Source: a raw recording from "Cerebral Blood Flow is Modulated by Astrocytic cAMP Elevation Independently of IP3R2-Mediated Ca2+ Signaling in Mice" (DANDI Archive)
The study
The authors ask whether a rise in cAMP in astrocytes, which wrap the brain's blood vessels, changes vessel diameter, and whether that needs calcium release through the IP3 receptor type 2 (IP3R2). In test mice, astrocytes carry bPAC, an enzyme that makes cAMP under blue light.

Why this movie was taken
It is one of many recordings, not chosen for what it shows. This is a control for the bPAC mice: male, 12 weeks, awake. The raw metadata names an Itpr2 mutant line; whether this animal lacks IP3R2 is not clear. Somatosensory cortex is viewed from above with a one-photon macroscope. Albumin-mScarlet labels plasma, so surface vessels are bright. Left: fluorescence. Right: smoothed change from the first 14 s, -5% black to +5% white, mid-grey none. Bright lines along both walls mean widening, dark lines narrowing; one of each means movement. Blue light is on from 14.2 to 15.2 s; its leak can dim all vessels. The clip runs 0 to 89.4 s, an excerpt with three raw frames averaged per frame (about 0.6 s). Sideways shifts were corrected and broad brightness changes divided out; slow, even vessel brightening can come from background bleaching. Scale not recorded.

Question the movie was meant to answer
In a control mouse, do surface vessels change in width or brightness around a blue-light pulse, and if so when and where?

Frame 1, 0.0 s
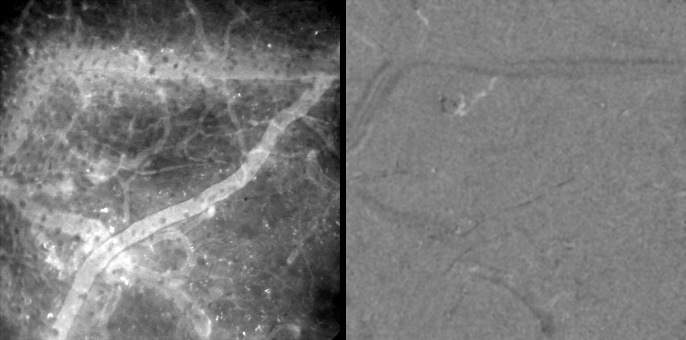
The system is the pial circulation over an awake mouse's somatosensory cortex, where arteries feed branches that dive into the tissue and veins collect the returning blood. Arterial smooth muscle sets vessel calibre, and astrocyte endfeet, unlabelled here, wrap the vessels that penetrate the cortex. The albumin-mScarlet fills plasma and is excluded by red cells, so brightness reports plasma content as well as lumen width. The sharp-walled diagonal trunk is probably an artery, since it passes over a blurrier, broad vessel; the wide upper vessel is probably a vein. The blue pulse will test what light and spontaneous activity do to these vessels without bPAC, and so without light-made cAMP in astrocytes.

The light is still off, and the network is near its resting average but not static. Faint dark lines along the upper vessel and parts of the trunk hint at slightly smaller calibre than the baseline mean, although small movement or refocusing could contribute. Parallel light and dark bands at the upper vessel's bend may be blood streams differing in red-cell content. One fine branch is brighter than its average beside a darker loop, probably because plasma and red cells are distributed unevenly through small vessels. These fluctuations precede the stimulus, so similar later ones cannot be credited to light.

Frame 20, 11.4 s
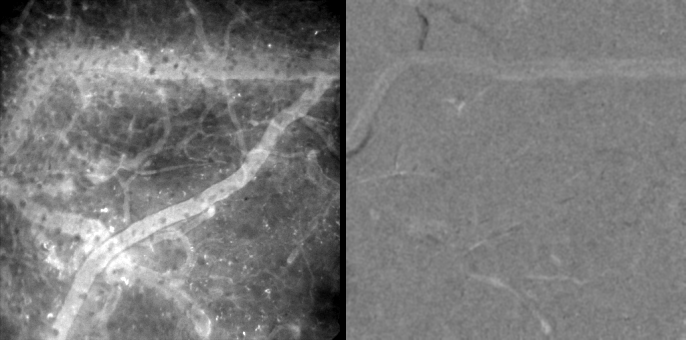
Still before the light, the probable vein carries blood whose plasma-to-red-cell ratio seems to drift over seconds. Its lumen darkened to a low around 1.8-3.6 s, was back at its average by about 4.2 s and is now slightly brighter than it; this dip and fast recovery fit bleaching poorly. The change forms long bands inside the vessel rather than matched lines on both walls, so I would now read the earlier dark lines there as blood content more than narrowing. Veins elsewhere carry tributary streams side by side before they mix, which probably explains the darker strip along one edge beyond the bend.

A small branch meeting this vessel has swung from bright to dark, and the lower curved vessel from dark to bright, so small vessels are not changing in unison. Changing flow or red-cell distribution upstream is a likely cause. The probable arterial trunk shows only faint, inconsistent edge lines and its width varies by about 1% at most, with no sustained dilation or constriction.

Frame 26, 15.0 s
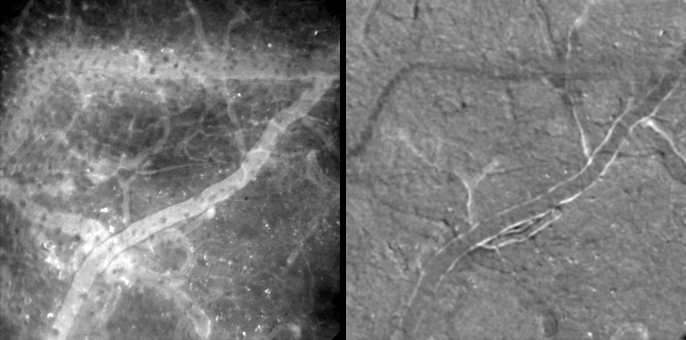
The probable arterial trunk has begun to dilate while the blue light is on: bright lines now run along both walls for most of its length, where none were consistent before the pulse. Several branches joining it brighten too, whereas the upper vessel shows no matched wall lines, supporting its identity as a vein. Smooth muscle relaxing in trunk and branches together would fit.

Without bPAC, light-made cAMP cannot explain this. Candidates are direct photorelaxation of smooth muscle, reported in other mice under blue light, or arousal from seeing the flash. Tissue-wide relief and one-sided wall lines on some vessels, already present at 14.4 s, suggest the brain also moved, perhaps as the mouse reacted. Defocus could mimic part of the widening, so persistence matters.

The vein, brighter than average until 14.4 s, is now darker, as is the trunk's lumen. Light leak probably contributes, so I would not yet read this as a change in blood content.

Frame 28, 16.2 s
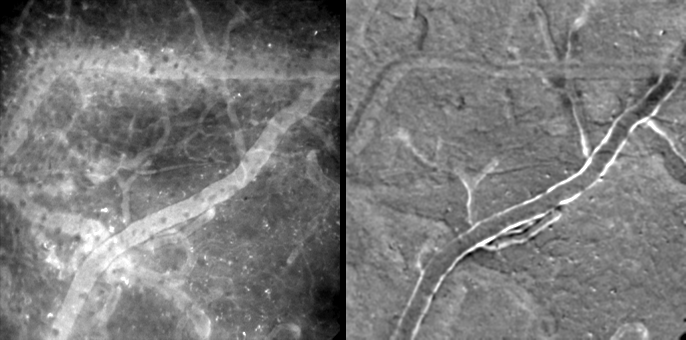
The arterial trunk keeps dilating after the blue light ends. Both wall lines strengthen sharply by 15.6 s and a little more by 16.2 s, now along nearly its whole visible length. Matched walls here but not on the vein make movement or defocus a poor main explanation. Several branches were already bright at 15.0 s and changed less afterward, so they may have opened slightly ahead of the trunk; relaxation spreading upstream from arterioles, known in other work, would fit, though display saturation limits this comparison. Growth after the light goes off fits smooth muscle relaxing slowly after a brief trigger, but does not separate photorelaxation from arousal.

The vein loses its darkening by 15.6 s, supporting light leak there. The trunk's lumen stays dark, so leak alone cannot explain it; perhaps faster inflow carries more red cells per volume of plasma. The small vessel beside the trunk shows paired light and dark edges, probably because the widening trunk displaces it.

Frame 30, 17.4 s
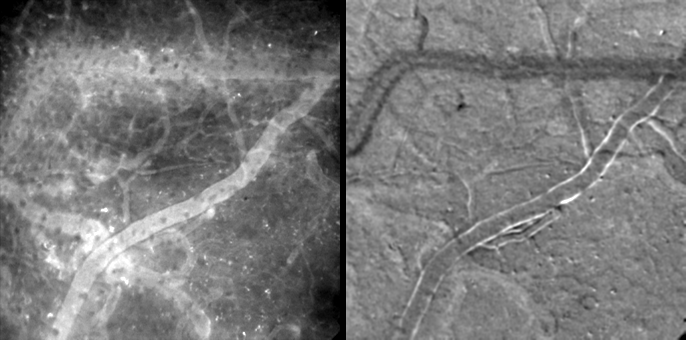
The arterial trunk has passed its peak and is starting to regain tone. Its wall lines weaken through 16.8 and 17.4 s but remain matched along most of its length, so it is still wider than at baseline. The forked branch beneath the probable vein fades most, and the others more modestly, so smooth muscle there may be recontracting too. A brief trigger whose effect outlasts the light by only about a second before reversing would fit, but photorelaxation and arousal both remain possible.

The vein darkens along its whole visible length between 16.8 and 17.4 s, well after the light, so leak cannot explain it. Meanwhile the darkest, upper part of the trunk's lumen lightens. One reading is that blood richer in red cells has crossed the capillaries to the vein. However, the vein's onset is abrupt, it dipped similarly before the light, and darker edges near its bend leave slight narrowing or refocusing possible.

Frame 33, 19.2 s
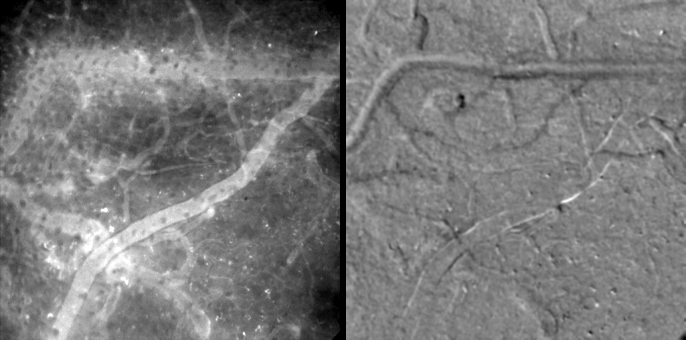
The arterial trunk has regained nearly all its tone. Its matched wall lines thin out at 18.0 s and are mostly gone by 18.6 s, about 3.5 s after the light ended, with the forked branch fading too. Smooth muscle has probably recontracted. The remaining streak on the trunk's lower wall is one-sided with a dark neighbour, so it may be leftover displacement. The trunk's lumen returns to grey as its width recovers, linking its darkening to the dilation.

The vein now separates into streams. Its uniform darkening gives way to a bright outer band, seen first before the bend at 18.6 s and reaching past it by 19.2 s, beside a darker inner band. A sharper dark streak starts abruptly where a small dark vessel appears to join. This fits plasma-rich blood flowing around the bend beside red-cell-rich tributary blood, and weakens narrowing as the explanation. Several thin vessels below also darken, probably tributaries carrying more red cells, though refocusing could contribute.

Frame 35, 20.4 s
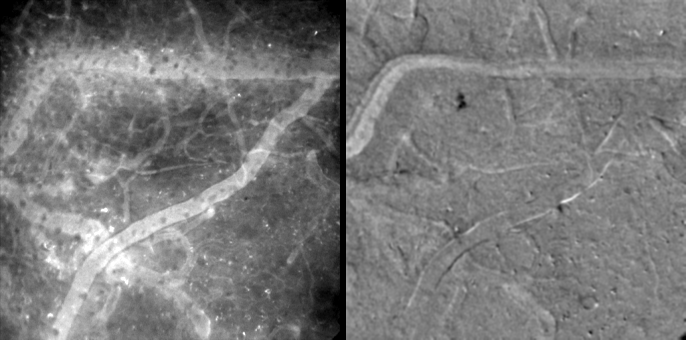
The dark phase in the vein is ending, as brighter, probably plasma-richer blood replaces the red-cell-rich stream. At 19.2 s the bright stream hugged the outer side of the bend. By 19.8 s the inner dark band had broken up into thinner stripes, and by 20.4 s most of the lumen before and around the bend is brighter than average, leaving only a thin darker strip along the outer side. The bright filling is weaker farther along the vein, which fits dilution by joining blood if flow runs that way. A fill across the lumen argues for blood content more than widening.

The thin dark vessels below fade by 19.8 s, together with the streak near the small junction. This supports tributaries as the source of the dark blood, although recovering focus could also contribute. One fine branch there brightens.

The arterial trunk shows no renewed dilation. Its lower segment pairs a bright wall with a dark opposite wall, so slight displacement probably remains.

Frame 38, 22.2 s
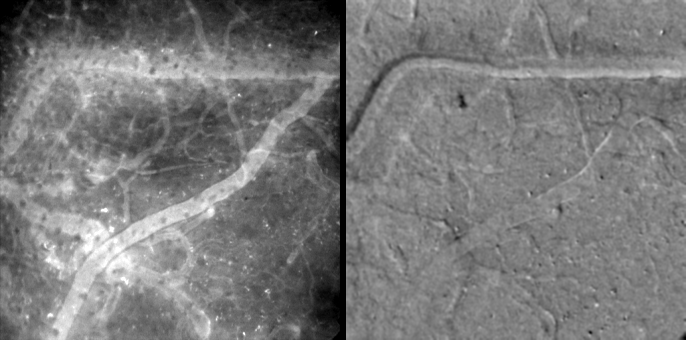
The probable vein is carrying successive parcels of blood with different plasma content, and plasma-rich blood now fills its far segment. That stretch, only weakly bright at 20.4 s, brightens strongly by 21.0 s, so I would now explain its earlier weakness partly by delayed arrival rather than dilution alone. This order supports flow from the bend into the straight segment. A small vessel above the vein brightens briefly at 21.0 s, so a plasma-rich tributary could also contribute.

At 21.6 s nearly the whole lumen at the bend is bright; by 22.2 s a dark, probably red-cell-rich stream hugs its outer side and tapers downstream. The earlier outer stream was bright, so its content varies over seconds. A broad dark band without an equally strong bright inner wall fits displacement or narrowing poorly.

The arterial trunk's residual edges fade by 21.6 s. The later thin line is mainly on its upper wall, suggesting slight movement rather than renewed dilation.

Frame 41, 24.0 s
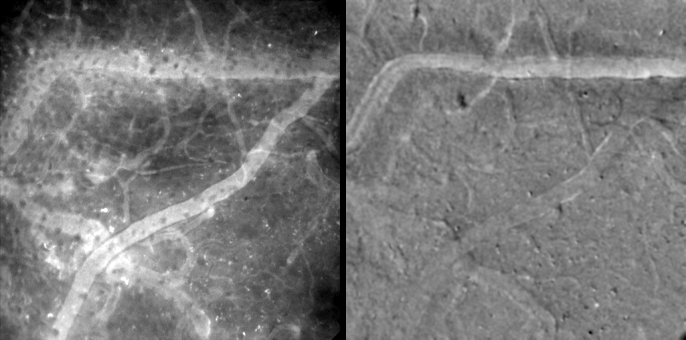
The probable vein has flushed out its red-cell-rich outer stream and now carries plasma-richer blood across nearly its whole lumen. The dark stream, still tapering past the bend at 22.2 s, reached the far segment by 22.8 s. At 23.4 s bright blood had replaced it at the bend, leaving only a thin dark stripe, and by 24.0 s the far segment was brightest. This repeated order strengthens the case for flow from the bend into the straight segment.

A small vessel below the vein brightens at its distal end at 23.4 s; by 24.0 s that end fades while the stretch reaching the vein brightens. A plasma-rich parcel is probably draining into the vein, supporting its venous identity. Another small vessel above also brightens, and the vein is brighter beyond these junctions, so tributaries likely contribute. What varies the plasma content upstream is not visible.

The arterial trunk keeps weak, mostly one-sided wall lines, giving no clear second dilation.

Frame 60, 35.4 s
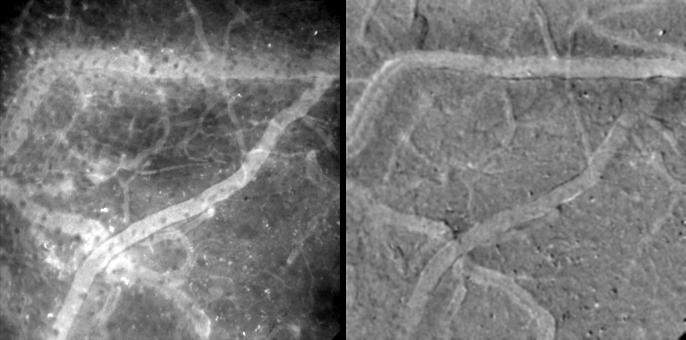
The arterial trunk dilates a second time, mildly and without light, about 11-12 s after the pulse. It widens by 2.5-3% at 26.4-27.0 s, as the forked branch and the branches joining the upper trunk brighten, and is back at its resting width by 28.2 s. Brief smooth muscle relaxation from spontaneous vasomotion or arousal would fit, although uneven wall lines show that it moved slightly sideways too. From then to 35.4 s it stays within about 1% of its resting width, so the thin dark lines at 33.6-35.4 s are not a contraction. Its lumen brightens slowly together with the lower curved vessel, so background bleaching probably contributes.

The vein has stayed brighter than its pre-light average since 23.4 s, where before the pulse it varied in both directions. It reached this level within seconds, so plasma-richer outflow fits better than bleaching, though a lasting small refocusing since the pulse is possible. Its streams remain separate. At 30.0 s a bright inner stream runs beside a dark outer one, while two fine tributaries on the inner side brighten. By 31.8 s the outer dark stream is gone and the tributaries have faded; one brightens again at 33.6 s.

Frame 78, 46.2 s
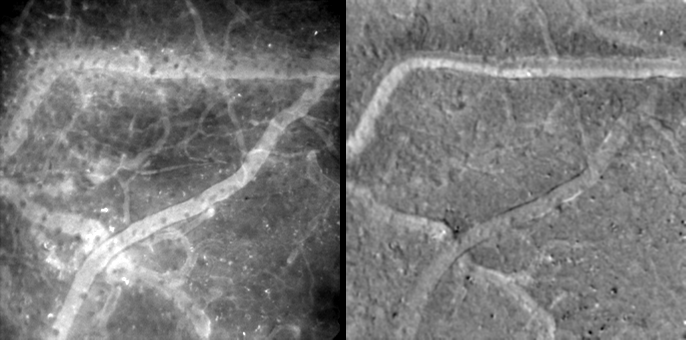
The arterial trunk stays within about 1.5% of its resting calibre, while the vein's blood content keeps changing long after the light. The trunk's bright lumen fades by 42.6 s and only partly returns, so steady bleaching cannot explain its earlier rise alone. At 43.2-43.8 s a bright lower wall faces a dark upper wall, most clearly along the middle of the trunk. That segment shifts sideways by about 5% of its width without widening, so this is displacement.

The vein dims before the bend at 37.2 s, then plasma-rich blood fills an inner stream beside a darker outer strip at 39.0-40.8 s. A fine inner tributary brightens at 40.2-40.8 s and largely fades by 42.6 s, probably delivering a brief plasma-rich parcel. At 45.6 s a dark, probably red-cell-rich strip runs along the outer side of the approach and bend. The plasma-rich inner stream returns strongly at 46.2 s, already bright before the bend, so its source lies upstream of that tributary. Such late swings make the vein's earlier darkening after the pulse weak evidence for a light response.

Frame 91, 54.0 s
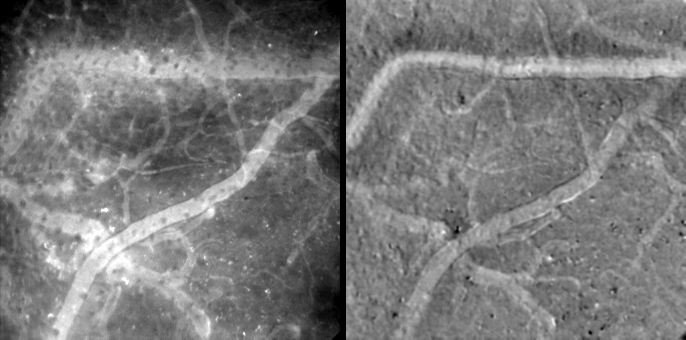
The probable vein keeps receiving plasma-rich blood, and a tributary on its inner side now contributes for several seconds rather than in a brief burst. This tributary begins to brighten at 47.4 s, is clear along its length by 48.6 s and stays bright, with some wavering, to 54.0 s, so its plasma content has probably risen, although slight widening is possible. The vein is already bright before this junction, so most of its plasma-rich blood still comes from upstream.

Along the bend, a thin outer stream separates from the main one at 47.4-48.0 s, just as a small vessel on the outer side brightens, and probably drains that vessel. By 48.6 s the separation has faded; it returns faintly at 50.4 s, then the lumen is more uniform by 54.0 s.

The arterial trunk shows no further dilation. Its bright lower and dark upper walls persist in the middle segment. Fine vessels stand out briefly at 47.4 s and again at 54.0 s, so small movement or refocusing probably recurs.

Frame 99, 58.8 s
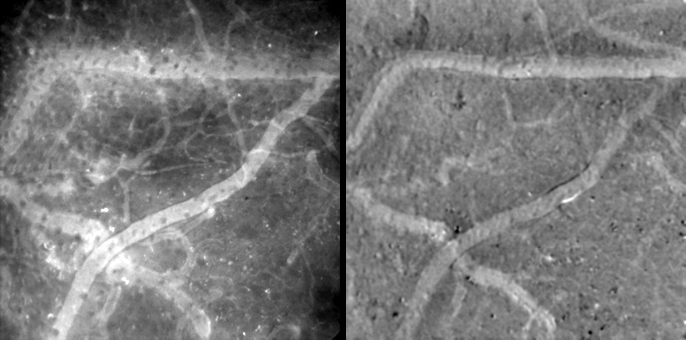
The arterial trunk briefly dilates again, about 42 s after the pulse and without light. It widens by 2% at 57.0 s, 4% at 57.6 s and 2% at 58.2 s, then is back at baseline by 58.8 s. Lower and middle segments widen together, the forked branch brightens and the small vessel alongside shows paired edges, so brief smooth muscle relaxation is likelier than movement alone. The bright lower and dark upper walls left at 58.8 s fit residual displacement.

The inner tributary's plasma-rich delivery ends, while the probable vein keeps receiving plasma-rich blood from upstream. The tributary stays bright through 55.8 s, has almost faded by 56.4 s and is indistinguishable from tissue at 57.0 s. This on-off change without matched wall lines fits shifting blood content better than dilation. The vein briefly dims at 54.6 s, then fills brightly across its lumen at 55.8 s, before the tributary's junction as well as beyond it.

A dark streak starts near that junction at 56.4-57.0 s on the opposite side of the vein, so another small vessel may add red-cell-rich blood there. By 58.2 s a dark line separates an outer stream around the bend; it is nearly gone at 58.8 s. A small vessel outside the bend has stayed dark since 55.8 s, probably from more red cells.

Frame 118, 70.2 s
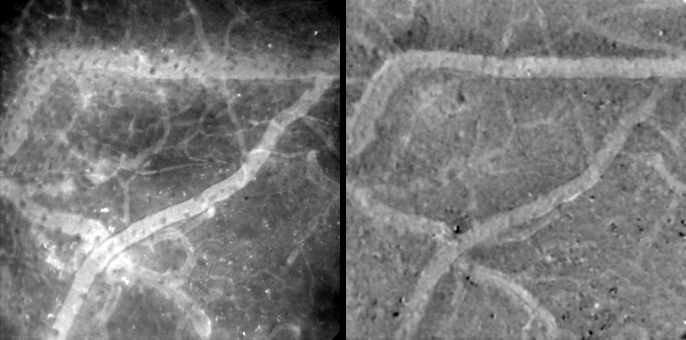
The probable vein still carries varying plasma-to-red-cell mixtures 45-55 s after the light, with no new vessel-wide response. At 60.6 s a thin plasma-rich outer stream lies beside a dark line before and around the bend, as a small vessel joining that side brightens. This supports a tributary stream, but the bright line also extends upstream of the junction, so that vessel is probably not its only source. By 61.2 s the separation has gone and plasma-rich blood fills the lumen; the vein dims by 63.0 s, then refills briefly at 64.8 and 68.4 s rather than progressively. By 70.2 s the approach is dimmer again. A fine inner vessel brightens at 68.4 s and largely fades by 70.2 s, probably from a brief plasma-rich parcel.

A diffuse patch of tissue inside the bend, beside a compact dark spot, slowly brightens after about 60 s. It has no vessel outline, so deeper plasma, slow refocusing or a local background change could each cause it.

The arterial trunk shows no further dilation. Its opposed wall lines weaken by 60.6 s, fitting relief of displacement, and its lumen brightens modestly without matched bright walls. Background bleaching or plasma content could explain that rise.

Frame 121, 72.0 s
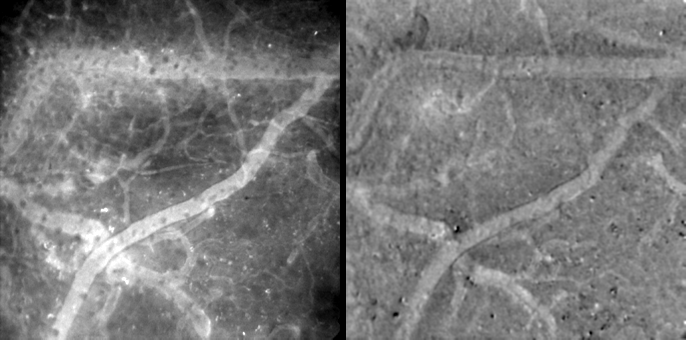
The plasma-rich filling of the probable vein is washing out, beginning upstream. The whole lumen is bright at 70.8 s. At 71.4 s the approach and bend dim and split into lengthwise streams while the far segment stays bright. By 72.0 s the bend is close to its average and the far segment has dimmed less. This order again fits flow from the bend into the straight segment, with redder-cell-rich blood arriving from upstream.

A fine inner tributary becomes visible at 71.4 s and reaches the vein as a clear bright line at 72.0 s, probably delivering a plasma-rich parcel. The vein is brighter beyond this junction, so the tributary may help sustain it, although delayed washout would look similar.

The arterial trunk still does not dilate. Its bright lower-wall streak fades, and by 72.0 s a thin dark line follows part of its upper wall. Several fine vessels fade too, so slight movement or refocusing is likelier than constriction.

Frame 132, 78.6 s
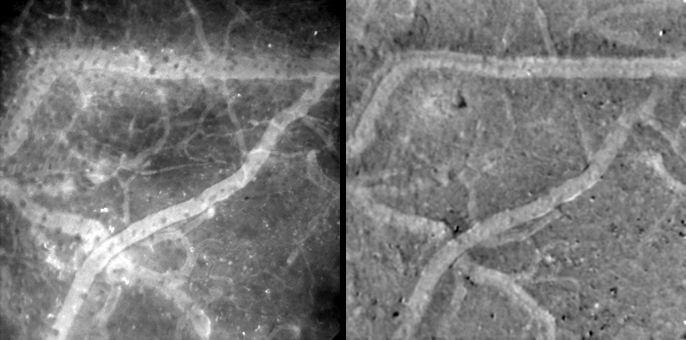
The probable vein refills with plasma-rich blood, so the washout at 72.0 s was brief. By 73.2 s the far segment is bright again, and a thin bright stream follows the outer side of the bend as the small vessel joining there brightens. That stream again extends upstream of the junction, so this vessel cannot be its only source. The lumen is more uniform at 74.4 s. A new dim phase starts before the bend at 76.8 s and reaches the far segment more fully at 77.4 s, then blood brightens again by 78.6 s, continuing the spontaneous swings in blood content.

The fine inner tributary stops its plasma-rich delivery by 73.2 s, resumes weakly at 73.8-74.4 s and then fades. A compact dark spot near its upstream end returns at 76.2 s and persists to 78.6 s. It was dark at this same site from 17.4 to about 29 s and intermittently since, so it is a fixed structure rather than a newly lodged cell. A small diving vessel with varying red-cell content is possible. The diffuse patch beside it keeps brightening.

The arterial trunk stays within about 1% of its resting width. By 78.6 s a short lower-wall line and the small vessel alongside stand out, fitting slight displacement or refocusing.

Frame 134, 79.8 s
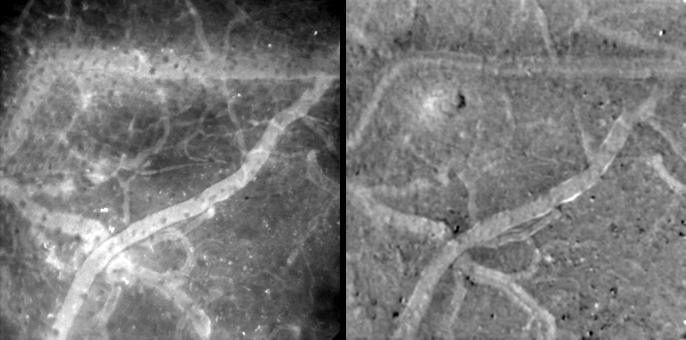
The arterial trunk probably dilates again, mildly and without light, about 64 s after the pulse. It widens by about 3% at 79.2 s and is still 1.7% wider at 79.8 s, with bright lines on both walls of its middle and upper segments where 78.6 s showed mainly a short lower-wall line. The forked branch brightens with it, and the small vessel alongside again shows paired light and dark edges, as it did during the first dilation, fitting displacement by a widening trunk. Surrounding tissue detail keeps its sharpness from 78.6 to 79.8 s, so refocusing explains this poorly. Spontaneous vasomotion or a brief arousal could relax the smooth muscle, so calibre can change here without blue light.

The probable vein dims along its bend and far segment almost together by 79.2 s. Blood-content changes usually cross the visible vein within about 0.6 s, so arriving red-cell-richer blood can look simultaneous at this sampling. The dark spot inside the bend persists beside the brightening patch, and its identity remains unknown.

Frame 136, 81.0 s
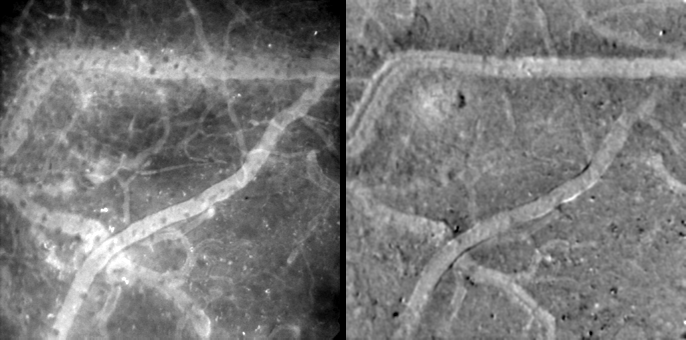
The arterial trunk's mild dilation is over almost at once. By 80.4 s its width is back at baseline, its upper wall line has gone, the forked branch has dimmed and the small vessel alongside has lost its paired edges. By 81.0 s a dark upper wall faces the persistent bright streak on the lower wall in the middle segment, fitting displacement without widening. A reversal within about 1.2 s is not too fast for smooth muscle here, since the first dilation lost about half its size in the same time. Trunk and branch returning together favours a brief relaxation, from vasomotion or arousal, over movement alone.

The probable vein again carries plasma-rich blood. Its far segment brightens first toward its inner side at 80.4 s, then across the lumen by 81.0 s. Meanwhile a dark line splits off a bright outer stream before and around the bend, probably red-cell-rich blood between unmixed streams. Such streaming supports real changes in blood content.

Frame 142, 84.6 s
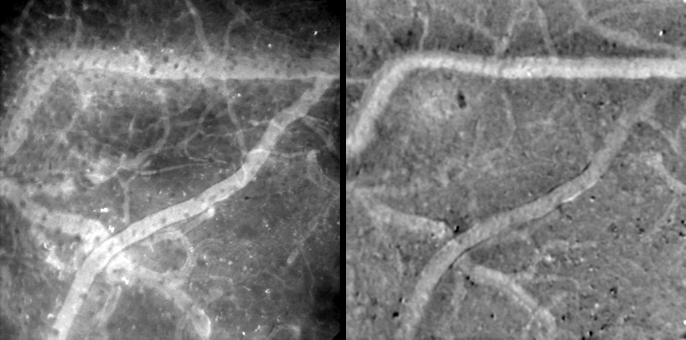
The probable vein fills again with plasma-rich blood after its streams separate and merge twice. The dark line beside the outer stream fades by 82.2 s, returns before the bend at 82.8 s and is gone by 84.0 s, when the whole lumen brightens. The small vessel joining the outer side is clearest when the streams are split and faint when they merge, strengthening the case that its inflow helps form the outer stream. Tributaries above the vein also brighten from 82.2 s and probably add plasma-rich blood.

The forked branch brightens at 81.6-82.2 s and fades by 82.8 s, while the small vessel beside the arterial trunk briefly shows paired edges. The trunk widens with them by about 2% at 82.2 s and is near baseline by 83.4 s, so a brief, mild relaxation is likelier than movement alone. Its dark upper wall returns by 84.6 s without widening, fitting displacement.

The dark spot inside the bend stays fixed through these changes, making transient refocusing a weaker explanation; its identity remains unknown.

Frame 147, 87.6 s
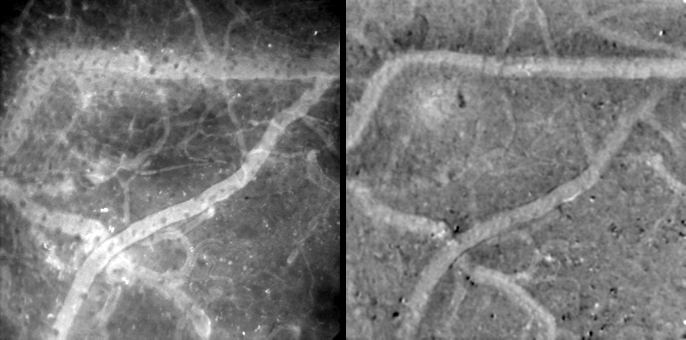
The probable vein goes through another brief washout and refill of plasma-rich blood. The approach and bend dim at 85.2 s and more at 85.8 s while the far segment stays brighter. The approach recovers first at 86.4 s, most of the lumen is bright by 87.0 s, and it dims modestly again by 87.6 s. Changes beginning upstream again favour blood content over vein widening.

The small tributary outside the bend, bright until 86.4 s, turns dark by 87.0-87.6 s, and its neighbour nearly fades. Red-cell-richer blood has probably entered both, although refocusing could add to such a near-simultaneous switch.

The arterial trunk's lower wall and the small vessel alongside brighten at 85.2-85.8 s, together with a short branch just above the trunk, and then fade. The trunk widens by only about 1% then, no more than it varied before the light, so slight relaxation and movement cannot be separated. The dark spot inside the bend stays in place but weakens toward the end of this interval, fitting a fixed site with changing content or focus.

